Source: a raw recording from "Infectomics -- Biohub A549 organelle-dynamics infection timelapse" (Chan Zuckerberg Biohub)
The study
The archive collects 3D timelapses of live A549 human lung adenocarcinoma cells carrying fluorescent organelle reporters, uninfected or given Zika or dengue virus, on a label-free and light-sheet microscope. With this marker, 12 dengue and 12 uninfected fields are listed.

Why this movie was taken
It is one field of the dengue condition (MOI 5), not chosen for what it shows. Top panel: light-sheet fluorescence, green = TOMM20 (mitochondria). The listed viral sensor (magenta) shows only background in this well, so its cells appear to lack it; no channel reports which cells are infected. Bottom panel: label-free phase of the same field, one plane. 33 frames, 24.9 min apart, from 5 h to 18.3 h after infection, taking the archive's hours post perturbation as the first frame; virus addition is not filmed. 0.168 µm per pixel. Fluorescence is a projection that may not span the cells' whole depth, shown with gamma 0.7 and fixed contrast; the brightest parts can saturate. Bleaching, drift and focus are not corrected. Fields of one well may overlap, so they are not independent replicates. Uninfected movies come from another well.

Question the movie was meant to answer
What, if anything, happens to the mitochondria and the cells during these hours after dengue virus is added?

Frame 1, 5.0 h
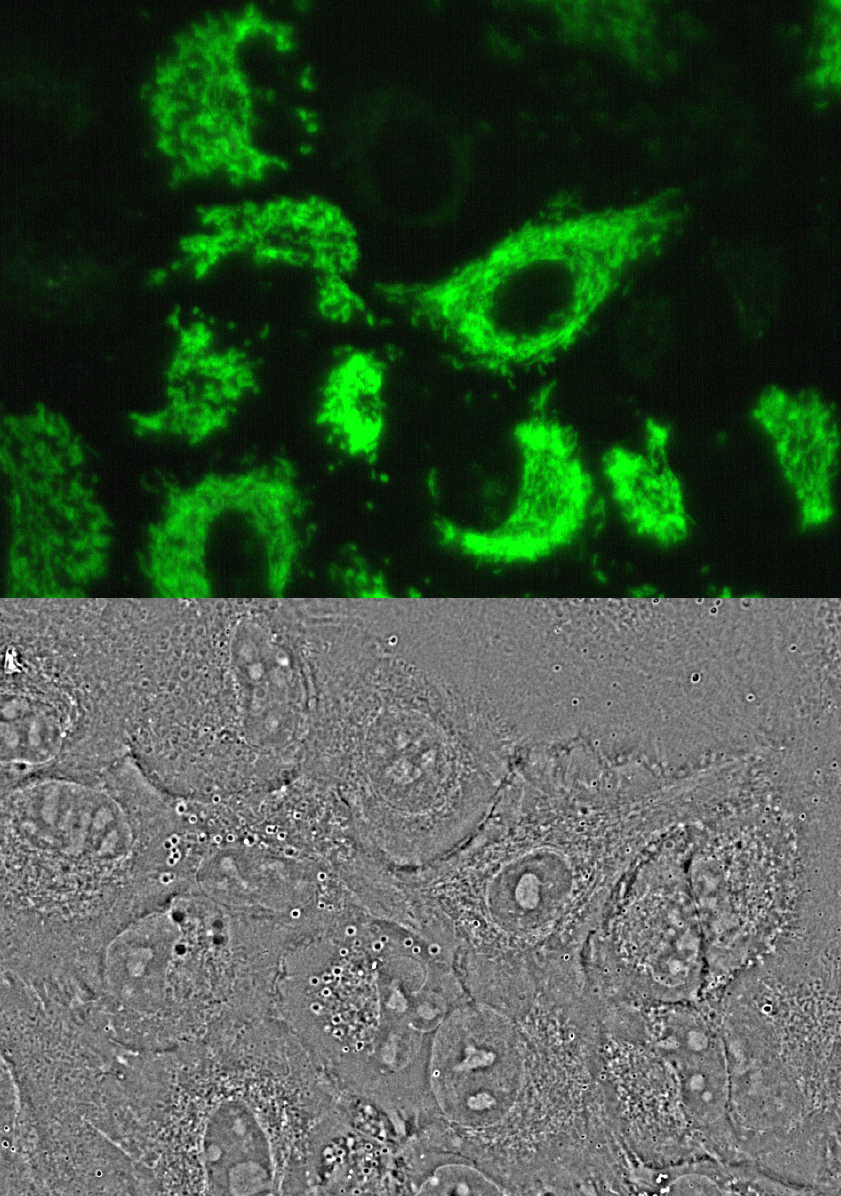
These A549 lung adenocarcinoma cells form a nearly continuous sheet; the smooth area beside it is at least partly covered by a very thin cell, because faint mitochondria lie within it. TOMM20, a receptor subunit of the outer-membrane translocase that imports nuclear-encoded proteins, outlines their mitochondria, which normally fuse, divide and travel along microtubules to match energy and signalling needs. Dengue enters by endocytosis and replicates on remodelled ER, which contacts mitochondria. In other work it has been reported both to elongate mitochondria (PMC8540793) and to cleave mitofusins, in A549 cells among others (PMC4696832), and mitochondria also carry MAVS, the platform for antiviral RNA signalling. The movie can therefore test for elongation, fragmentation, clustering or death, but not say which cells are infected.

At 5 h, early in a typical dengue cycle, most cells look intact: they are spread and flat, with nuclear outlines and distinct nucleoli, although two adjoining low-TOMM20 cells are still compact and raised. Mitochondria already differ between cells. The spindle-shaped cell packs threads around its nucleus and into its tapering ends, several neighbours hold theirs in a crescent on one side, and others have shorter pieces. One dense cluster lies beside a lobed nucleus among round vesicles, probably lipid droplets or lysosome-related bodies. Some cells visible in phase show almost no TOMM20, probably because reporter expression varies. This diversity is the starting point, and cannot be credited to virus.

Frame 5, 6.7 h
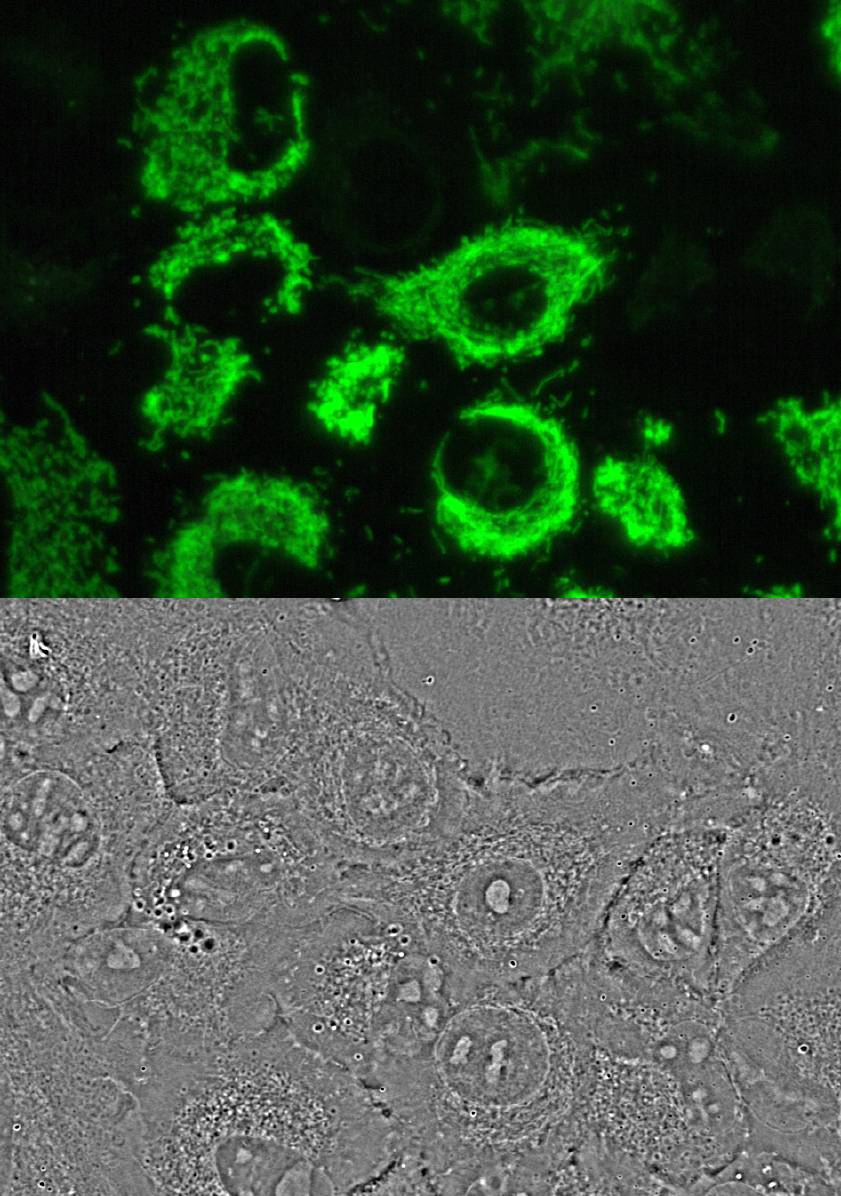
The cells are rearranging their mitochondria around the nucleus without visibly breaking up the network. The crescent-bearing cell does this most clearly: the arms of its crescent extend step by step until they nearly encircle the nucleus, which has become rounder, and a few threads now lie over or under it. The upper-left cell also closes its ring, while the spindle-shaped cell pulls in its long tapering end and its mitochondria retreat with it. Microtubule motors and cell-shape change probably drive this together.

Long threads persist, and the dense cluster beside the vesicles loosens, so neither wholesale fragmentation nor progressive collapse is evident. Ordinary motility could explain all of this, and nothing points specifically to dengue.

Two neighbouring cells with little TOMM20 flatten, revealing their nuclei and nucleoli; they may be daughters respreading after division.

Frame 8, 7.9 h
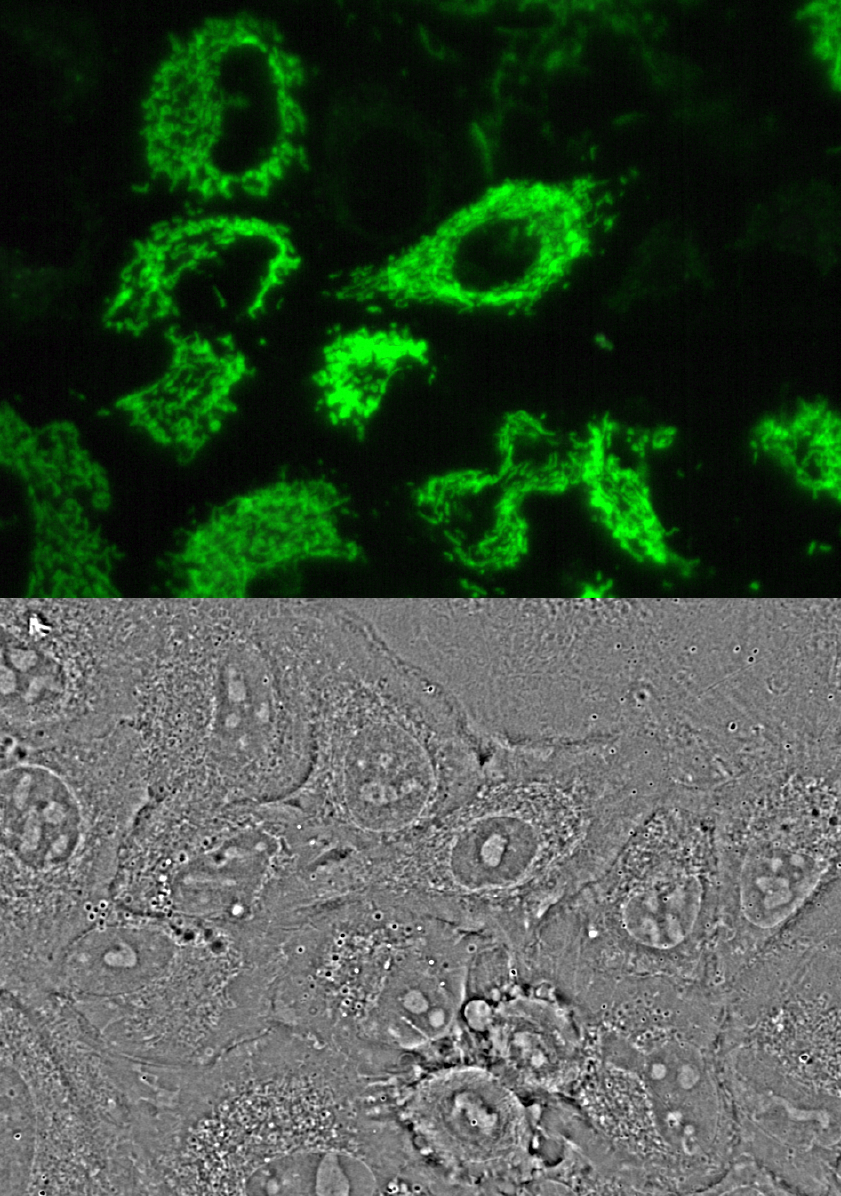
The crescent-bearing cell divides, passing its mitochondria to two daughters. At 7.1 h it still has a nuclear outline and nucleoli. By 7.5 h both are gone, chromatin has condensed into a granular cluster, and the mitochondrial ring has loosened into threads around it, which fits prophase or early prometaphase. Metaphase and anaphase fall between frames. At 7.9 h two blebbing daughters lie side by side, attached to their surroundings by what look like retraction fibres, with mitochondria crowded where they meet, consistent with telophase or cytokinesis. The blebs probably reflect cortical contractility rather than death, since both daughters keep thread-like mitochondria.

The nuclear rounding and ring closure I attributed to ordinary motility at 6.7 h were therefore probably preparation for mitosis.

The spindle-shaped cell re-extends a tapering end, so its earlier retraction was reversible, and the other networks persist. Division shows that this cell can still cycle after virus addition, but not whether it is infected.

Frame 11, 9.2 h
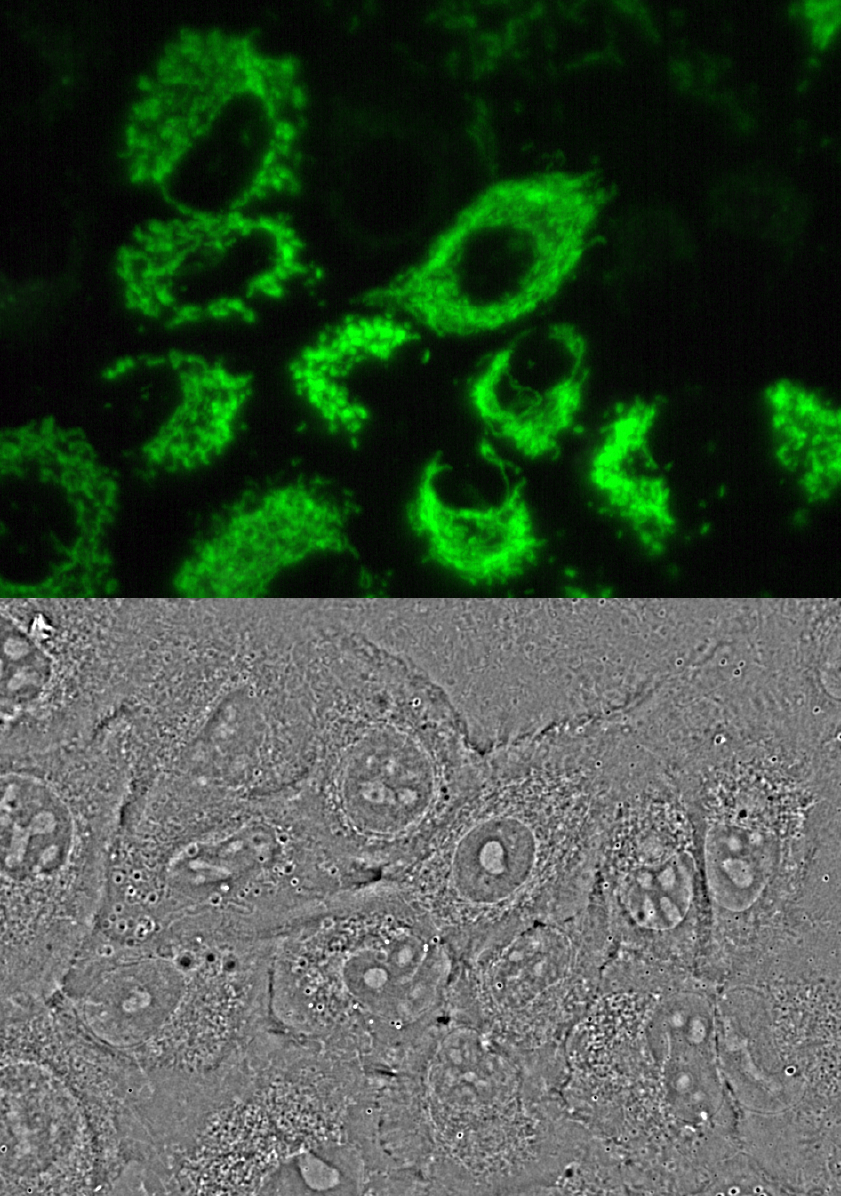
The two daughters finish leaving mitosis and rebuild interphase organisation. By 8.3 h both have stopped blebbing and flattened, with nuclear outlines and several small nucleoli, showing that nuclei reassembled within about 25 minutes. Their mitochondria first encircle the nuclei, then by 9.2 h gather mostly on one side, leaving long thin threads along or across the nucleus. Probably the re-formed microtubule array and dynein draw them toward the centrosome while mitochondria fuse again, though fusion is not resolved.

Other cells diverge. The cluster beside the vesicles opens into an arc around its nucleus, and the arch-shaped network on the left closes into a ring while that nucleus stays elongated with nucleoli, so ring closure alone does not announce mitosis. Mitochondria in these cells and the upper-left cell look shorter and thicker. Softer focus contributes, but the daughters' threads remain sharp, so some fission or swelling is possible. Stress, illumination or infection could cause it; none is established.

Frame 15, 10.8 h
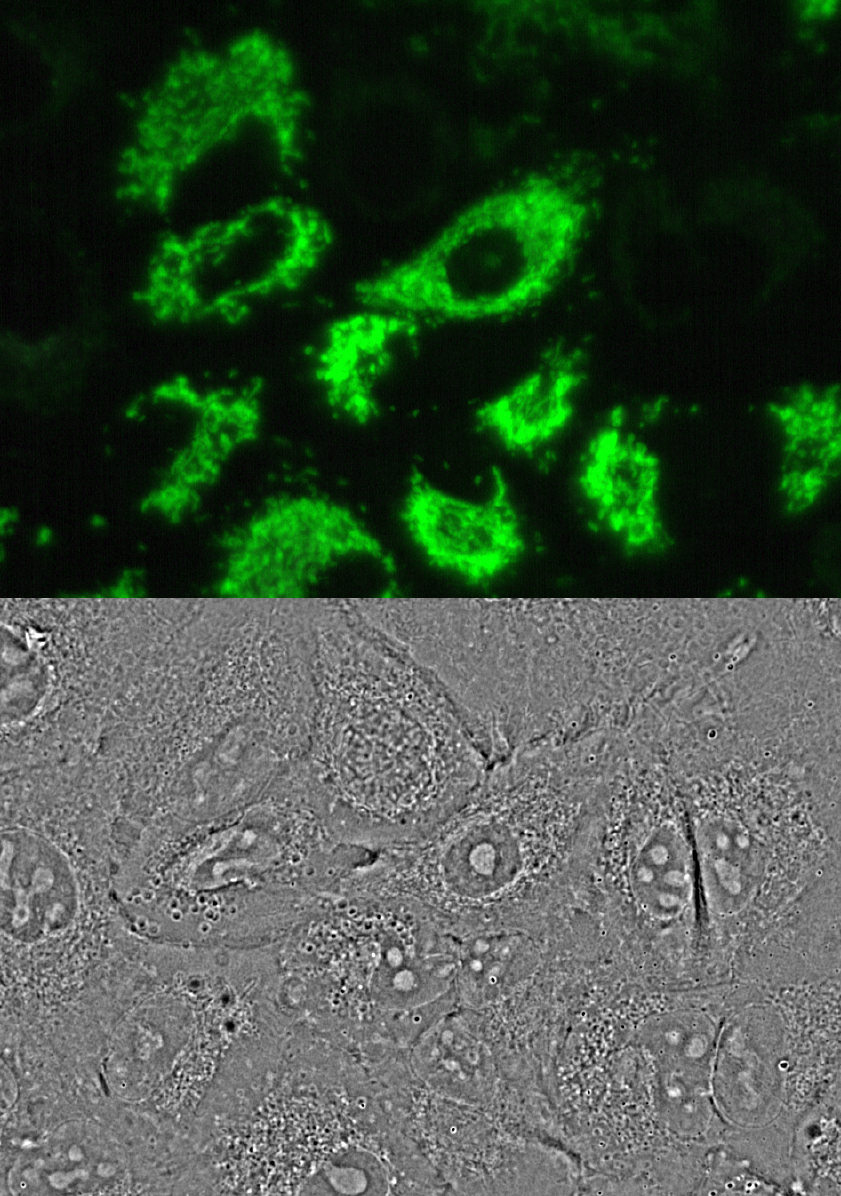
A second cell enters mitosis, so proliferation continues in this field nearly 11 h after virus addition. The low-TOMM20 cell above the spindle-shaped cell keeps its nuclear outline and nucleoli through 10.4 h. By 10.8 h both have given way to a coarse granular mass, consistent with chromatin condensation and nuclear-envelope breakdown. A cell at the lower-left edge may also have divided: it contracts at 9.6 h, and a nucleus with several nucleoli lies there by 10.4 h, but the field edge hides the proof.

The earlier daughters keep maturing. Their nucleoli become easier to distinguish, and the upper daughter withdraws its long threads into a compact cluster beside the nucleus, probably by dynein-driven transport. The lower one keeps only short projections.

The upper-left cell reopens its ring, while the vesicle-rich cell gathers its mitochondria more tightly. Distinct threads at 10.0 h in the left-hand cells weaken my suggestion of progressive fission or swelling. Small detached pieces surround several networks, but no shared infection response is evident.

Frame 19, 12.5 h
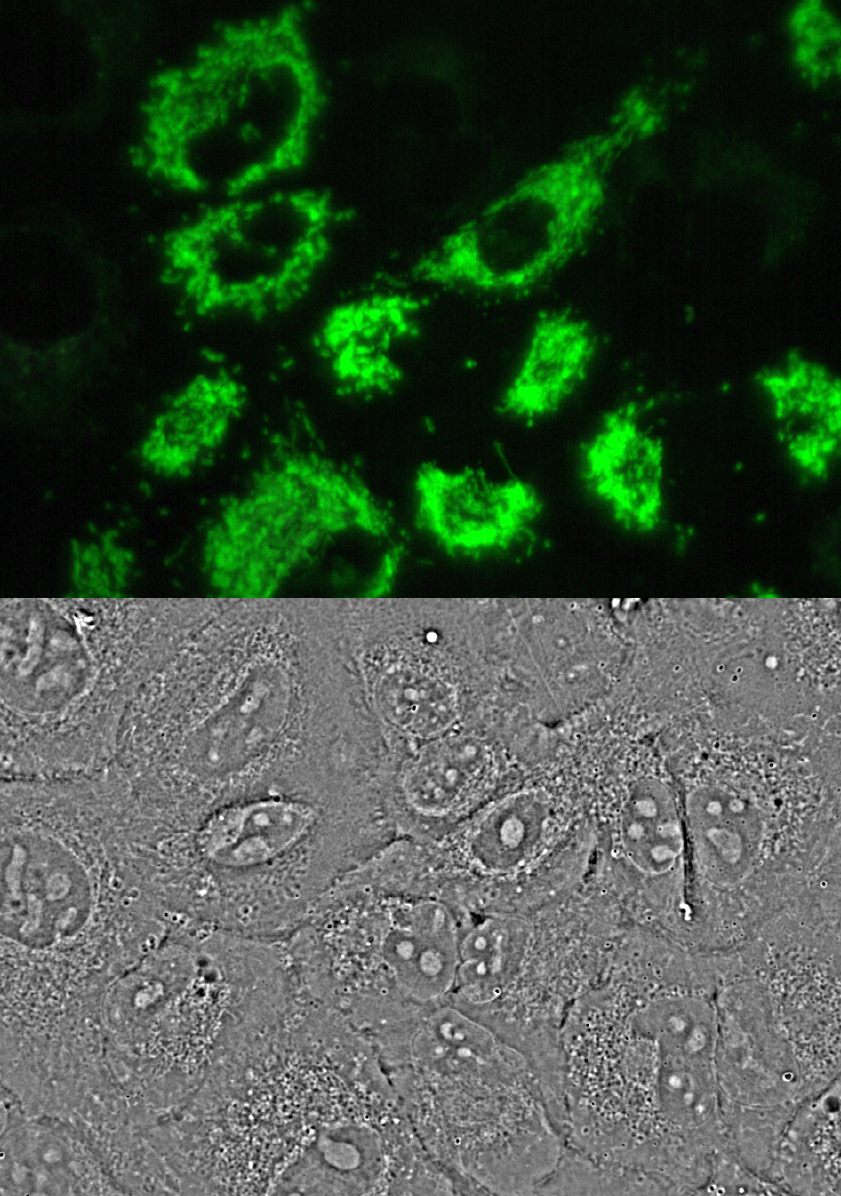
The second dividing cell completes mitosis, confirming the chromatin condensation seen at 10.8 h. By 11.2 h it has rounded and retracted, with its chromatin gathered centrally, probably near metaphase. By 11.7 h two daughters lie in its place with blebs and retraction fibres at their margins, and by 12.5 h both have respread, with nuclear outlines and several nucleoli. With so little TOMM20, their mitochondrial inheritance cannot be followed.

The spindle-shaped cell polarises: it sends mitochondria into a lengthening process while its opposite tail shortens and its nucleus shifts the same way. This fits migration with microtubule-based transport, perhaps helped by space opened as its neighbour rounded up.

The upper-left cell closes its ring again with nucleoli intact, and a cell below draws its branched network into a compact oval. Fine threads are clear in the earlier daughters at 12.1 h, while the ringed and vesicle-rich cells hold shorter, thicker pieces. Mitochondrial form still varies by cell, without a field-wide shift attributable to dengue.

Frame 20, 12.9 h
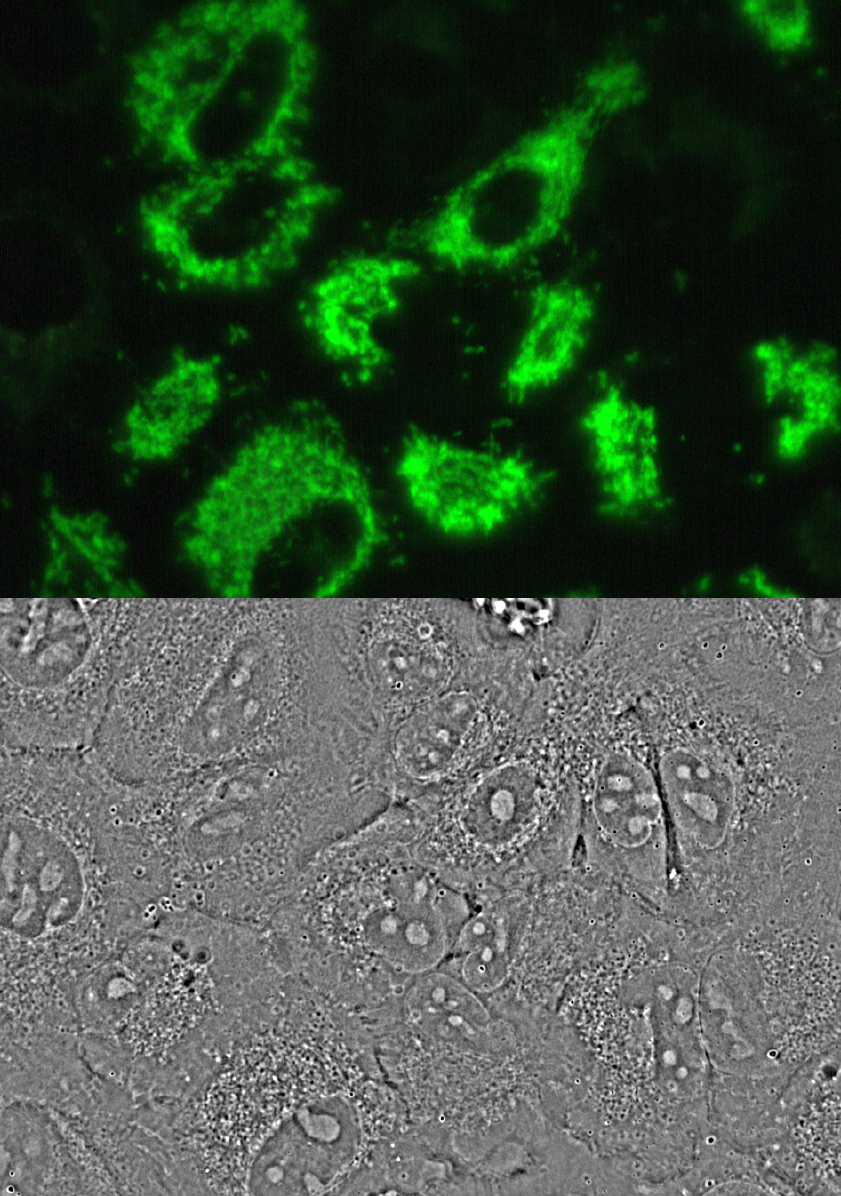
The cells mostly keep their organisation, with mitochondria shifting around nuclei rather than the networks collapsing. The upper daughter of the first division lays its mitochondria in a deeper crescent against its nucleus, and its sister's cluster becomes narrower. Below them, a neighbour spreads its dense cluster into a fan with arching threads. Microtubule motors and nuclear movement probably drive these small changes. The spindle-shaped cell keeps its polarity, and the second pair of daughters retains intact interphase nuclei.

The left-hand ringed cell's sharply outlined, compact nucleus now looks fainter and flatter with nucleoli still present, which argues against it having begun apoptotic shrinkage. Its mitochondria look blurred and thick, but softer focus prevents calling this swelling.

At the upper edge, a strongly refractile, granular body comes further into view. It already touched that edge at 12.1 and 12.5 h, so it did not arise suddenly from the flat cell it covers. It could be a dying cell or detached material moving in; the frame edge leaves this unresolved. No shared response to dengue has emerged.

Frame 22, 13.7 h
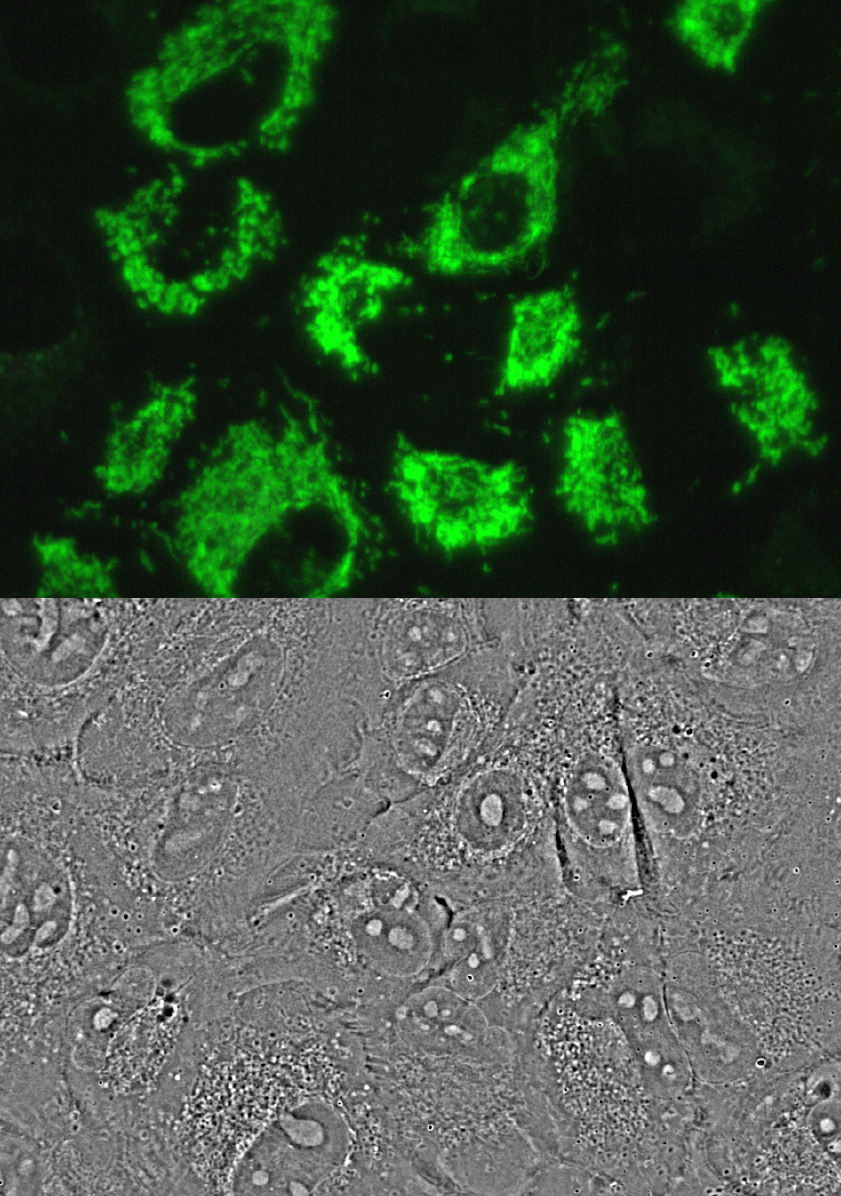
The left-hand ringed cell now carries mainly short, thick mitochondria, while a neighbour at comparable sharpness keeps long threads. Its separate pieces became distinct by 13.3 h, and they average about 2 µm against about 3 µm at 7.9 h, so blur does not explain their form. This makes the fission or swelling I suspected earlier more plausible in this cell, though no division event is resolved. Its ring closes, then opens into a U as the elongated nucleus, nucleoli intact, reorients, so nuclear or cell movement probably reshapes it.

At the lower left, the cell that drew its network into a compact oval appears to deform its nucleus: by 13.3–13.7 h the outline is lobed and indented around the packed granular cytoplasm that holds its mitochondria. Crowded organelles or cytoskeletal tension could do this, and it need not mean damage, since the vesicle-rich cell also began with a lobed nucleus.

The large cell below extends thin, branching threads from its dense network, probably along microtubules. The spindle-shaped cell partly empties its process of mitochondria, so that delivery was reversible. The lower first-division daughter widens its cluster again.

The refractile body at the upper edge is gone by 13.3 h with no daughters visible, favouring drifting material or a detached cell over mitosis. Responses remain cell-specific, with no field-wide dengue effect shown.

